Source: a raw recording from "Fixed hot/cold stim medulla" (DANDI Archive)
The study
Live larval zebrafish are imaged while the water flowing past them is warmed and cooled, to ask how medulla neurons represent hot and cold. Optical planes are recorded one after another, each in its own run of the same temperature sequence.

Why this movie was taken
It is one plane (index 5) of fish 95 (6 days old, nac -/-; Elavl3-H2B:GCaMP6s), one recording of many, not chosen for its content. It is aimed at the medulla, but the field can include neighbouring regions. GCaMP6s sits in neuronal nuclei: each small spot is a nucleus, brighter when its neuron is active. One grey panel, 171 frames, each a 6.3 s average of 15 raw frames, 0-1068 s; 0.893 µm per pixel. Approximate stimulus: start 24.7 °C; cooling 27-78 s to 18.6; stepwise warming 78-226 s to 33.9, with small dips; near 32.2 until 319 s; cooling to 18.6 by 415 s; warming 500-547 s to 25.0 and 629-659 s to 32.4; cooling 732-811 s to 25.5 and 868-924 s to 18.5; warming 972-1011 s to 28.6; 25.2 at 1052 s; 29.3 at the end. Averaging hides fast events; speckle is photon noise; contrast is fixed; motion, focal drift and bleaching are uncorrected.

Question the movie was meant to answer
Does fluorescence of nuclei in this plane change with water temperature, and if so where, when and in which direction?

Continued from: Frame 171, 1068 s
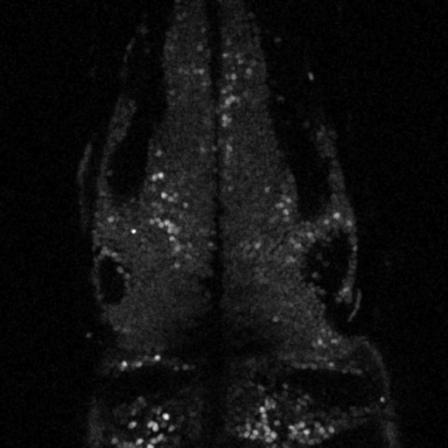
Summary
Hindbrain neurons, probably driven by trigeminal and other skin thermosensory input, formed different active groups in cold and heat. Sustained firing brightened their nuclear GCaMP6s. During each cooling into the cold range (about 31-75, 371-415 and 880-930 s), a lateral rostral group beside one dark pocket became crowded with bright nuclei, and activity involved both medullae near the coldest point, perhaps through premotor or arousal circuits. When cooling stopped, the group adapted by about a third but stayed near twice its resting level through the cold holds, as did caudal midline and scattered cells. Early warming then silenced most of this activity near 82-101, 515 and 986 s.

Heat recruited other lateral medullary neurons on both sides, abruptly, as warming passed about 30 °C (163 and 653 s). They stayed bright through both warm holds with little adaptation and faded slowly during cooling. A rostral trio built up more slowly in heat and outlasted it. A brief bilateral burst at 999 s, during the fastest warming, came with tissue movement. Depth shifts altered which cells were visible throughout, so these statements rest on comparing views at matching depth.

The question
Yes, in both directions, although single-cell tuning cannot be read. A lateral rostral group rises during cooling below about 25 °C, and many medullary neurons join near 18.5 °C (75, 415, 930 s); part of this persists in constant cold (477 s). More caudal lateral groups rise near 30 °C (163, 653 s), hold through heat (232, 672 s) and fall over the next cooling. Caudal midline neurons rise in cold and fall in heat. Frames 232 and 930 s show the contrast best. Matching planes at 25 °C lack these patterns, so depth drift does not explain them, but it prevents reliable cell counts and thresholds, and unrecorded swimming could contribute.

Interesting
1. Heat activity shows hysteresis. The lateral cells were still quiet when warming reached 29 °C (157, 647 s) but remained about twice their resting level on cooling to 27.5-28.7 °C (352, 773 s). The rostral trio was dark at 628-647 s, intense by 716 s, and faded only at 823-861 s, in water already near 25 °C. Persistent firing is one explanation and tissue lagging the water another. Confidence is moderate. Slow ramps with a thermometer beside the fish and volumetric tracking would test this.

2. The 999 s burst was about three times brighter than matching planes and included cells that jumped at 163 s. Both followed rapid warming and both came with signs of movement, so they may combine warming rate with motor drive. Confidence is high that it was real and low about its cause. Repeated fast and slow ramps with tail recording, with and without paralysis, would separate the two.

3. Caudal midline neurons may be suppressed by heat, opposing the lateral warm cells. In matching planes they more than doubled in cold and fell by half or more in heat (170-238, 659-672 s). Confidence is moderate, since inhibition and loss of excitation look alike. Imaging them while silencing the lateral warm cells would test for inhibition.

